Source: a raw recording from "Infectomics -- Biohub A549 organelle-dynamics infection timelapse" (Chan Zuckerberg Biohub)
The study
Live A549 human lung adenocarcinoma cells carrying a fluorescent organelle reporter are imaged in 3D over time on Mantis, a combined label-free and light-sheet fluorescence microscope. Conditions filmed with this marker are uninfected control (12 fields, wells B1 and B4) and dengue virus at MOI 5 (12 fields, wells B2 and C4).

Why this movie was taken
It is one uninfected control field, from well B1 (no virus or vehicle added), recorded for comparison with infected wells; it was not selected for what it shows. Top panel: fluorescence, green = TOMM20 (mitochondria). A magenta viral sensor is listed, but this well shows only background there, so its cells appear to lack it. Bottom panel: label-free phase of the same field, one plane. 0.178 µm per pixel; 33 frames, 28.3 min apart, from 3.5 h to 18.58 h after the other wells were infected. Fluorescence was not recorded in frames 19 and 29. It is a projection that may not span the cells' whole depth, shown with gamma 0.7; the brightest parts can saturate. Bleaching, drift and focus are uncorrected.

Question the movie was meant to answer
How do the mitochondria and the overall appearance of uninfected cells behave over about 15 h, as a baseline for infected wells?

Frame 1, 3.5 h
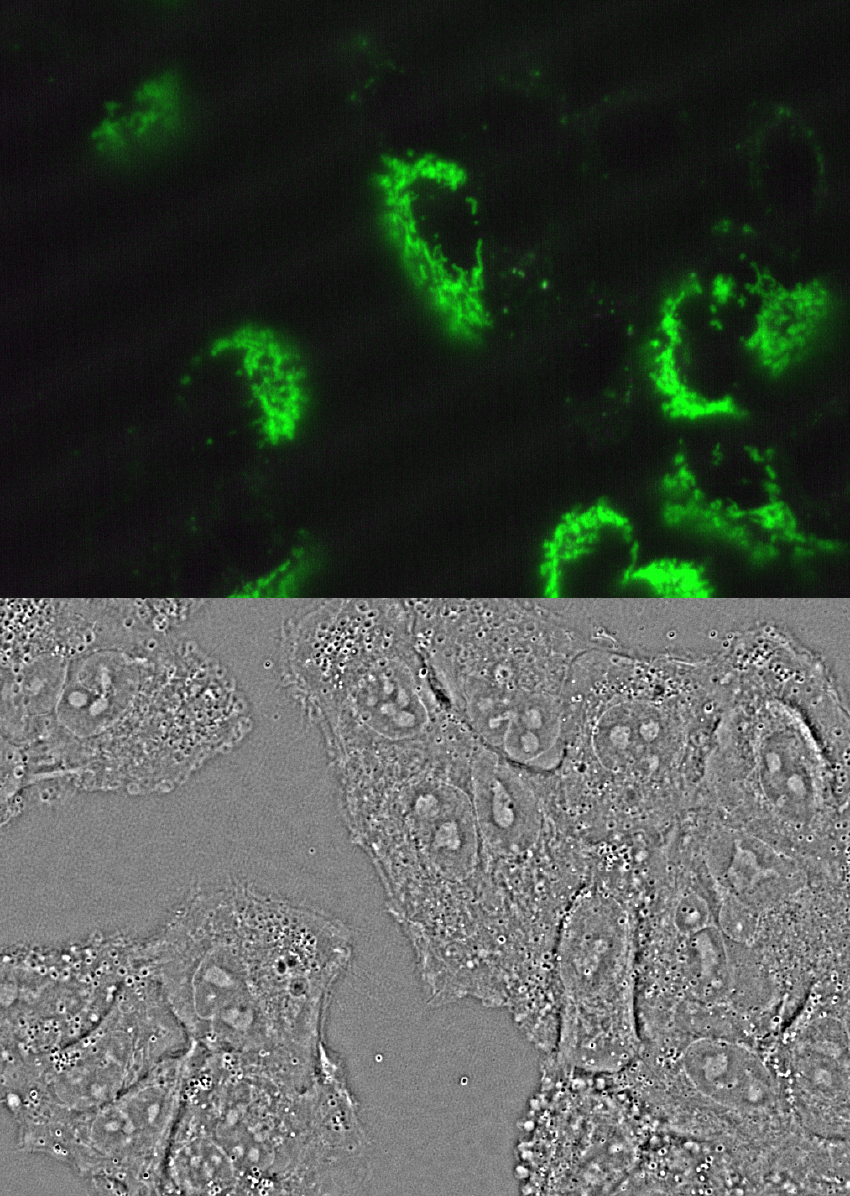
These A549 cells, an epithelial line from a human lung tumour, grow as flat, cohesive islands. Their mitochondria make ATP, buffer calcium and serve as a platform for antiviral signalling through MAVS. TOMM20 is a receptor of the outer-membrane import complex, so its reporter outlines the organelle but does not measure its activity. Mitochondria are normally remodelled by fusion, fission and transport along microtubules. In other work, dengue virus impaired mitochondrial fusion by cleaving mitofusins (PMC4696832), so this virus-free well shows how much change occurs without infection.

The cells look mostly healthy: they are well spread, with prominent nucleoli and thin, ruffled margins facing bare substrate. Nuclei are intact, although one right-hand cell carries a small, round, nucleolus-containing compartment against its main nucleus, probably a nuclear lobe or large micronucleus, plausible in an aneuploid tumour line. Phase-dense granules, probably lipid droplets and endolysosomes, crowd some cytoplasm. One cell at the lower edge of the right-hand island is thicker and more vesicle-filled, perhaps stressed or just less spread.

Only some cells express the reporter strongly, so dim neighbours do not necessarily lack mitochondria. In the bright cells, mitochondria pack around the nucleus as short tubules and tangled threads, leaving the nucleus dark. In several edge cells they lie mainly between nucleus and free margin, which may reflect cell polarity. The dense clumps are too crowded or blurred to tell fused networks from fragments.

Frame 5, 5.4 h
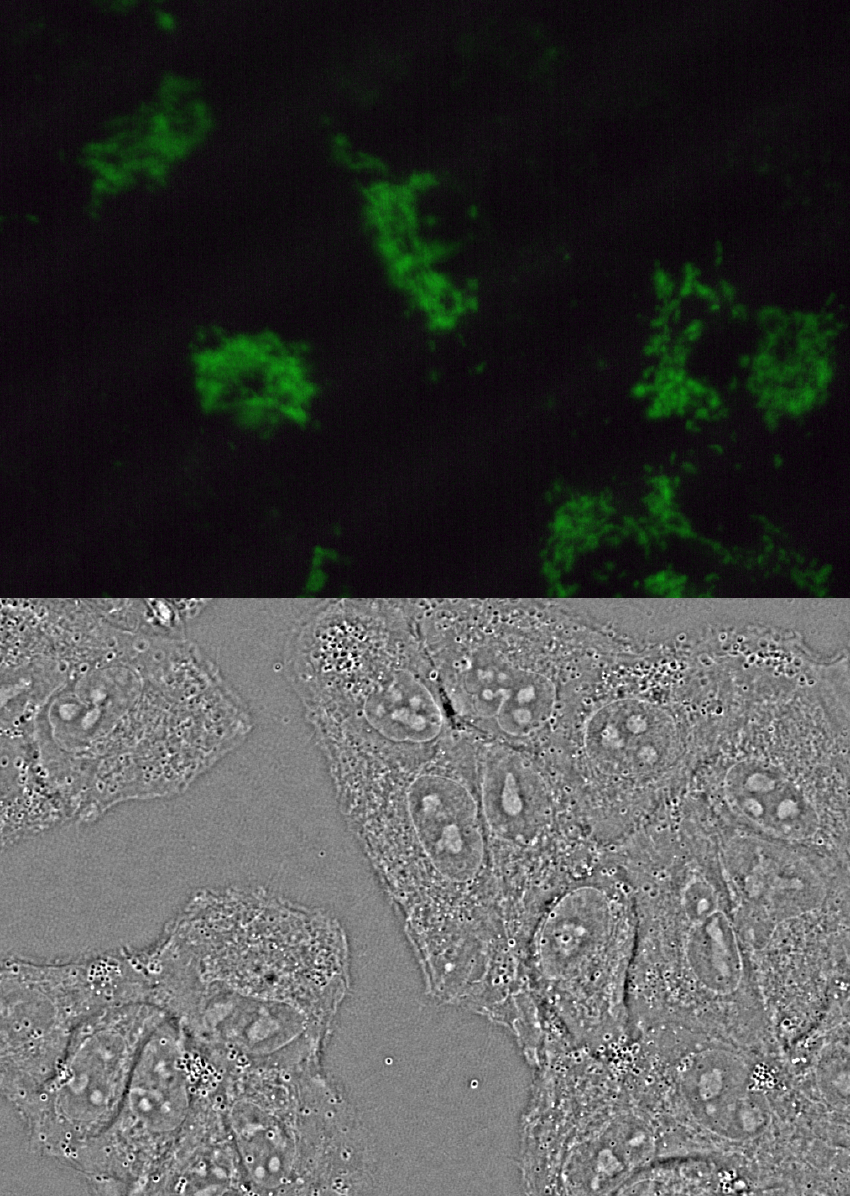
The cells keep spreading and repositioning their organelles without virus. The thick, vesicle-filled cell at the lower edge of the right-hand island has flattened, mostly within the first half hour, and now shows a clear nucleus with nucleoli. This favours incomplete spreading over lasting stress.

The lower-left island's edge cell is bounded by two free margins. Its nucleus moves about 7 µm back from the upper one and turns, while the centre of its mitochondria swings through roughly 70 degrees in 1.5 h, from the flank facing the right-hand island to the flank facing the upper gap. Coupled nuclear and microtubule-based organelle movement could produce this. It need not mean that the cell is acquiring polarity, because the mitochondria faced bare substrate before and after, and the cell edge has advanced little.

Tubules and short pieces reshuffle around the other nuclei up to 4.9 h, with no lasting collapse or fragmentation. The sudden TOMM20 dimming and blurring at 5.4 h strikes every bright cell at once while the cells look healthy in phase, so a changed focal or illumination plane is likelier than reporter or mitochondrial loss; fragmentation cannot be judged there.

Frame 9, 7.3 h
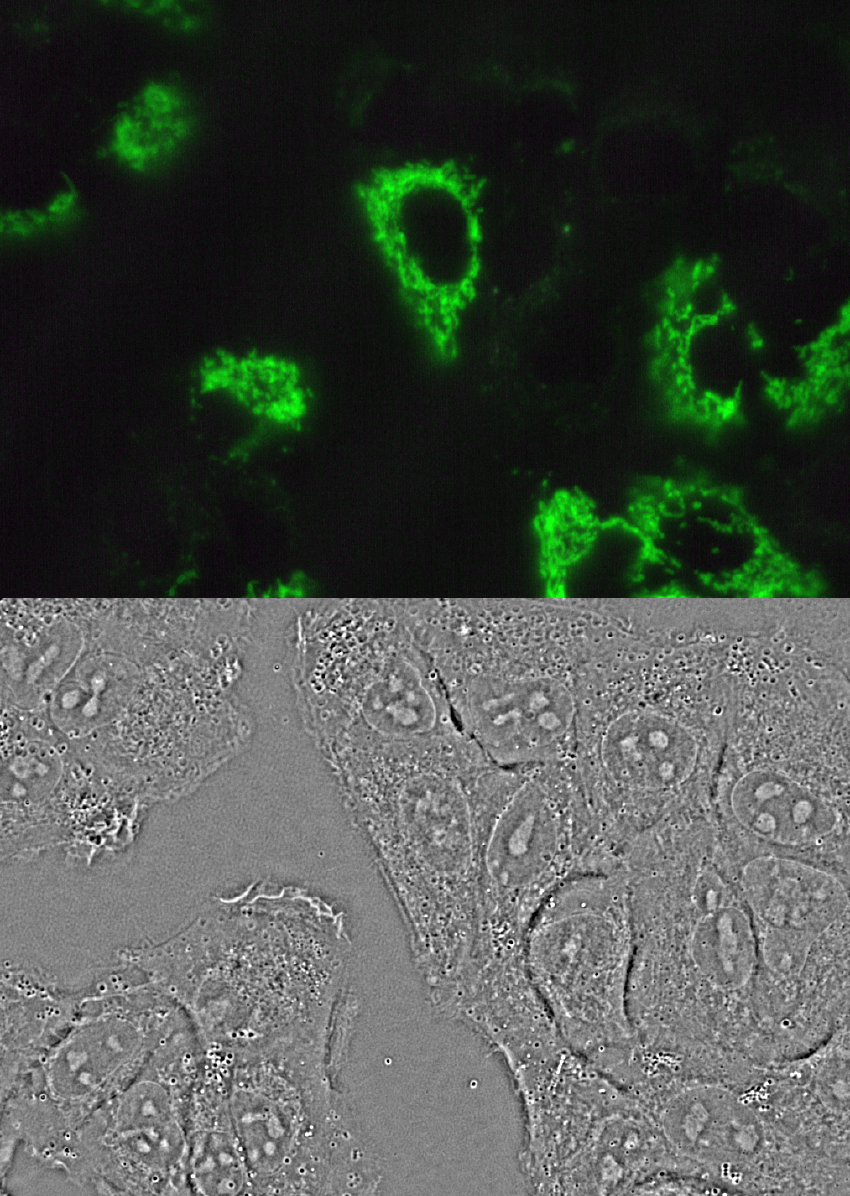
The edge cells are probing the bare substrate by actin-driven ruffling. Small folds appear at the free margins at 6.8 h, and by 7.3 h they form strong crests on the lower-left island's edge cell and a crumpled patch on the island above. Neither margin gains much ground, so protrusion is probably being balanced by retraction or poor adhesion. In the lower cell, most mitochondria stay between nucleus and ruffling front, consistent with polarity; they may supply ATP there, but this reporter cannot show it.

TOMM20 returns in all bright cells by 5.9 h, confirming that the 5.4 h dimming was optical rather than biological. Distinct tubules and short rods coexist. In the right-hand island, mitochondria ring one nucleus, while in a lower cell the broad arc beside its nucleus thins to a single strand between 6.8 and 7.3 h, probably through microtubule-based transport, though tilt or focus could contribute. Uninfected mitochondria can thus redistribute within half an hour without general fragmentation.

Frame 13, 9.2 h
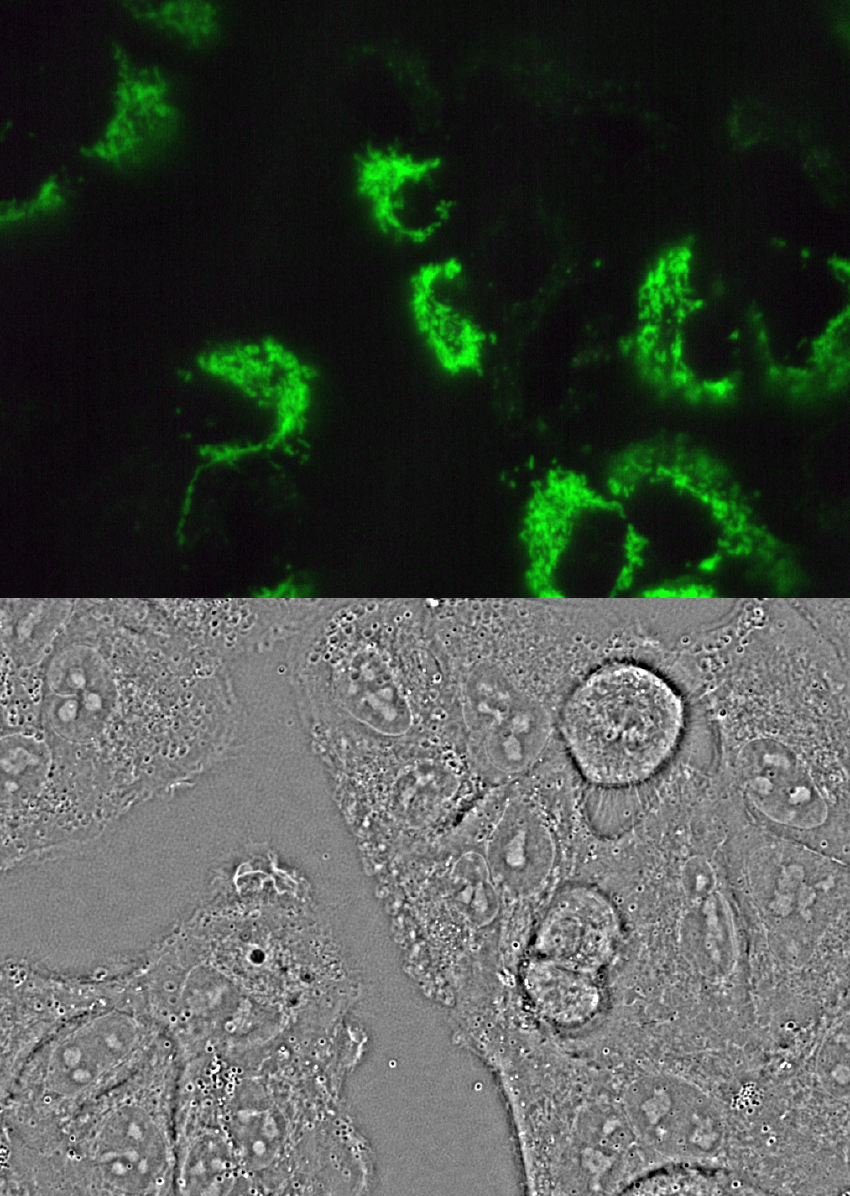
Cells of the right-hand island are proliferating, and mitosis drives the largest mitochondrial rearrangement so far. The cell whose mitochondria ringed its nucleus contracts and thickens by 7.7 h, as short TOMM20-marked pieces scatter around a dark centre probably occupied by chromosomes and spindle. By 8.2 h two daughters have each inherited a share, and radial rows in the lower one suggest organisation along microtubules. By 8.7 h mitochondria outline re-formed nuclei; by 9.2 h they gather into crescents as both daughters spread. In mouse zygotes, loss of Drp1 clumps mitochondria and prevents their even partitioning (PMC12339001); Drp1-driven fission is likely here but not resolved.

A dim neighbour is already thick and blebbing at 7.7 h, round by 8.2 h, elongated at 8.7 h and pinched into two lobes by 9.2 h, so it takes about 1.5 h from rounding to division. Another loses its nucleoli by 8.7 h, probably in prophase, and by 9.2 h is round, with central clumps like condensed chromosomes, still anchored by retraction fibres; mitosis is far likelier than death. Transient rounding and scattered mitochondria therefore belong to the uninfected baseline.

In the lower-left edge cell, mitochondria extend from the margin around the nucleus, including one long strand, without dividing.

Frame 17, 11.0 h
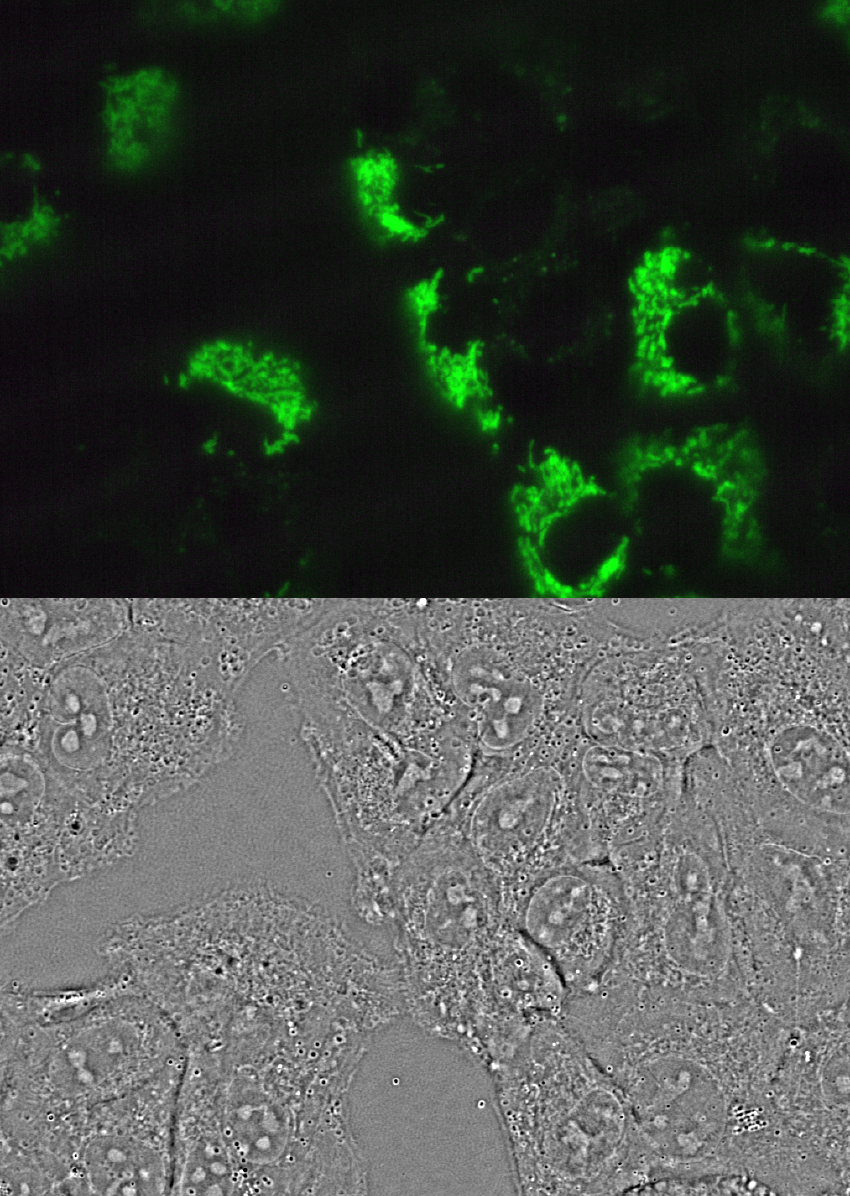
The islands have begun to join across the bare gap. By 9.6 h the upper-left cells have met the top of the right-hand island, closing the gap there. The lower-left edge cell ruffles until 10.6 h, then within half an hour pushes out a broad, thin sheet that appears to meet the right-hand island, whose opposing margin also spreads toward it. Branched-actin protrusion probably drives this advance, now outpacing the retraction that balanced it earlier. Stable junctions would need a junction marker to show. The cell's long mitochondrial strand is no longer seen by 9.6 h, and most of its mitochondria lie on the advancing side, as they already did before the sheet appeared.

The cell anchored by retraction fibres was indeed in mitosis: it has split by 9.6 h, and its daughters are flat with nucleoli by 11.0 h. In the dim pair, one daughter has re-formed a clear nucleus while the other remains thicker.

The lower bright daughter of the first division spreads its mitochondria along the island edge. Elsewhere tubules shift around nuclei without general fragmentation, so healthy cells divide, migrate and keep mostly tubular mitochondria.

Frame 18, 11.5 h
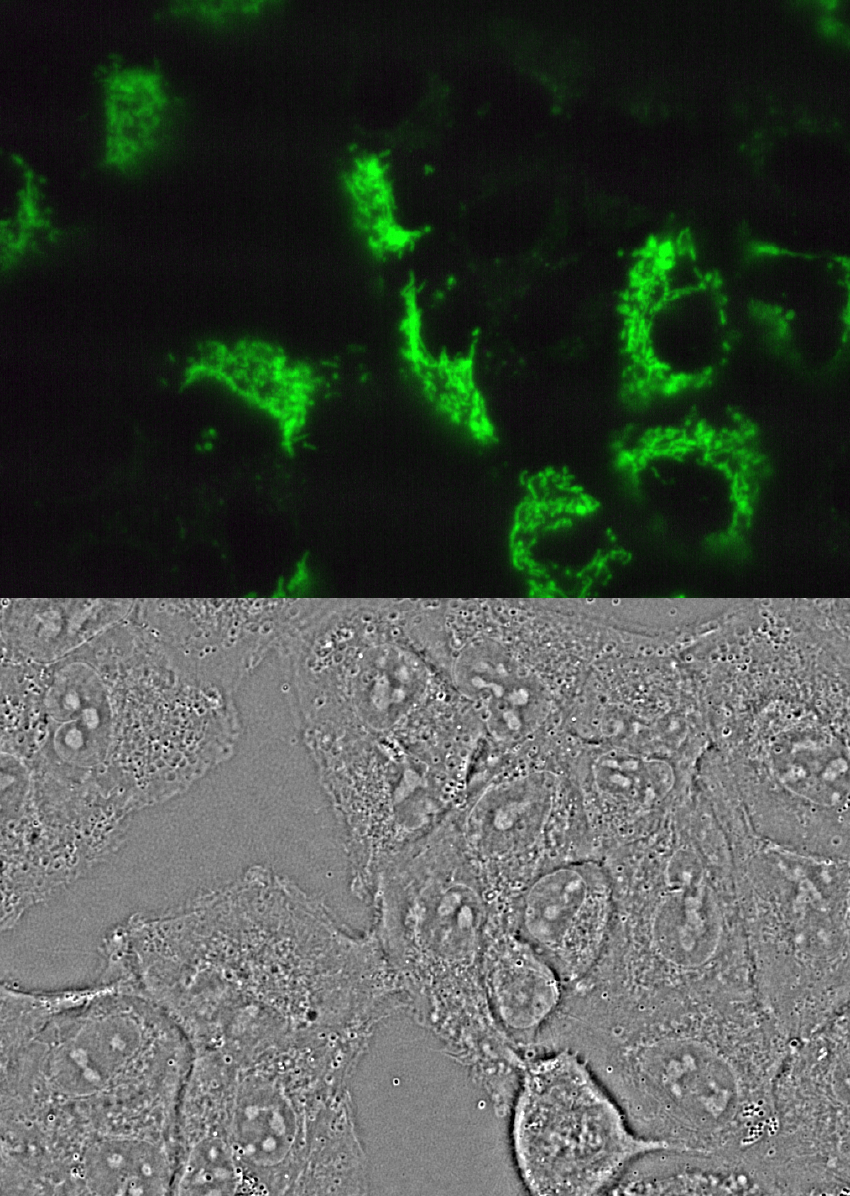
A cell at the lower edge of the joined island pulls itself in and thickens within half an hour, most likely rounding up for mitosis through cortical actomyosin contraction and loosened adhesions. At 11.0 h it was flat, with a clear nucleus and nucleoli. Now it has a sharp, phase-dense boundary, and coarse clumps like condensed chromosomes gather at its centre with no nuclear outline, which suggests prometaphase. A tapered process still tethers it to its neighbours. Its mitochondria loosen from a compact cup into separate, long, curved threads bordering a dark central region, and have not broken into the short pieces seen in the first division, so mitochondrial shape varies between cells in early mitosis. Simple retraction remains possible until chromosomes separate or daughters appear.

The bridge between the islands holds, and the margins on either side of it are now drawn into concave arcs, suggesting that the contact bears tension. The thicker daughter of the dim pair now shows a clearer nucleus. In the earlier bright daughter at the island edge, mitochondria draw into a more continuous band, probably by transport, perhaps with fusion.

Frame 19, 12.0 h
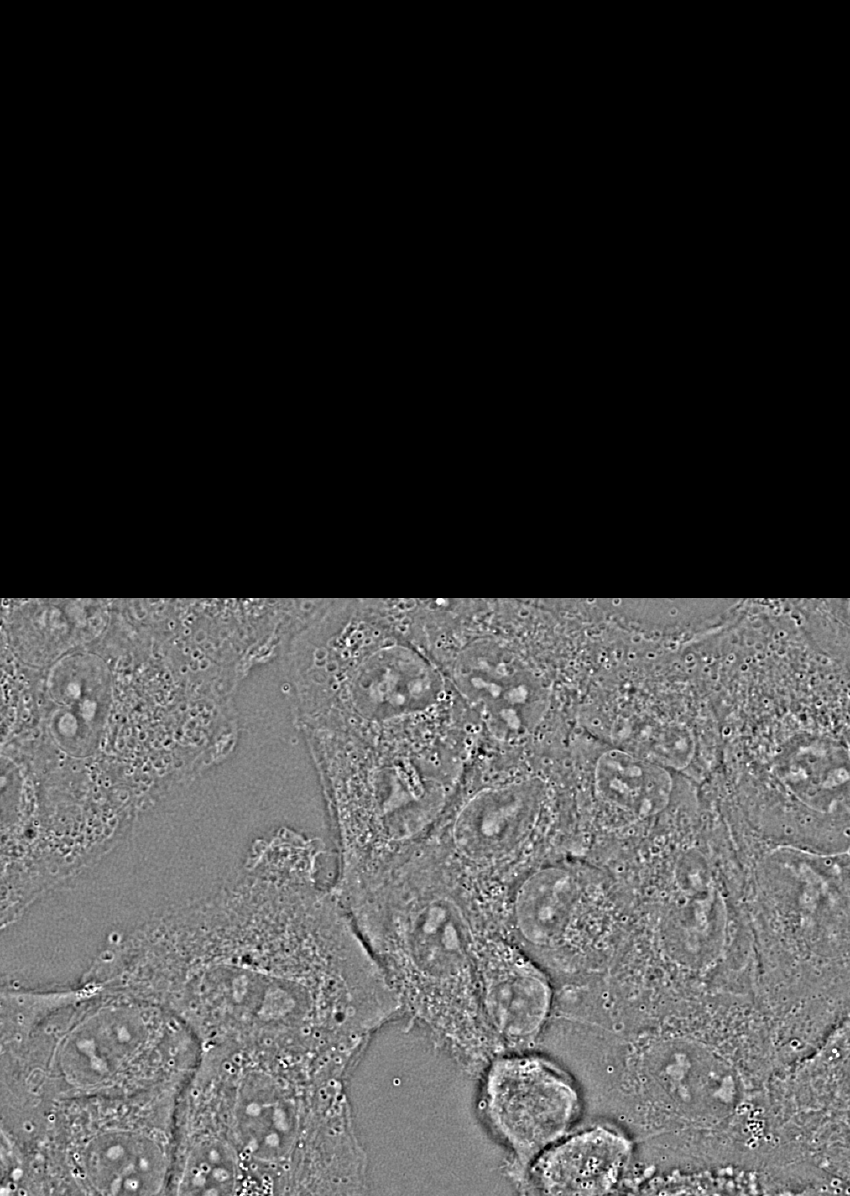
The cell that rounded at the lower island edge has divided, which settles the choice between mitosis and simple retraction in favour of mitosis. Where one thick body lay at 11.5 h, two compact, phase-dense daughters now press together, so chromosome segregation and actomyosin-ring furrowing probably both took place within this half hour. The daughters have not yet re-spread, and a last cytoplasmic bridge between them could still persist. How they shared their mitochondria cannot be judged, because fluorescence was not recorded here; the dark panel is not a loss of TOMM20.

The lower-left edge cell extends its contact with the right-hand island along a sharp, dark-edged border, and folds up a ruffle where that border meets the open gap. Its nucleus and nucleoli now show clearly, perhaps because it has flattened or shifted into focus. The other cells remain flat and intact.

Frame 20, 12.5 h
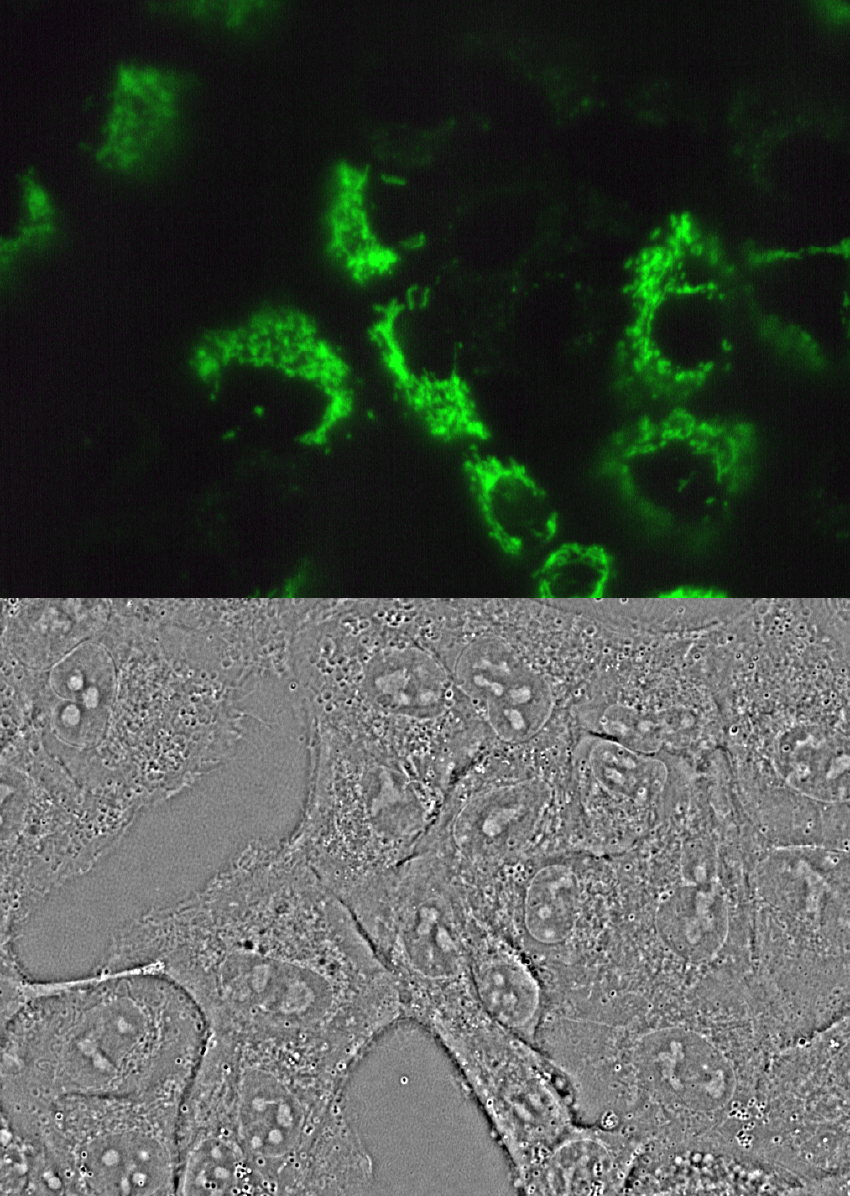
The division at the lower island edge is now moving from cytokinesis into interphase. Within half an hour the two compact daughters have flattened. The upper one stretches along the bare gap, its nucleus showing elongated, nucleolus-like bodies, while the lower one shows a rounded nuclear outline. Relaxing cortical tension and rebuilt adhesions probably drive this re-spreading. TOMM20 settles the question left open at 12.0 h: both daughters inherited mitochondria, already arranged as partial rings of threads and short tubules around each nucleus. Whether they divided and then re-fused in between was not recorded.

The lower-left edge cell extends its contact with the right-hand island where it was ruffling, and its mitochondria form an arc capping the nucleus toward the gap and the new contact. At the other end of that gap, the upper-left cells' margin now meets the lower island, enclosing the bare patch. Other bright cells keep mixed short tubules and rods beside dark nuclei, without general collapse or fragmentation.

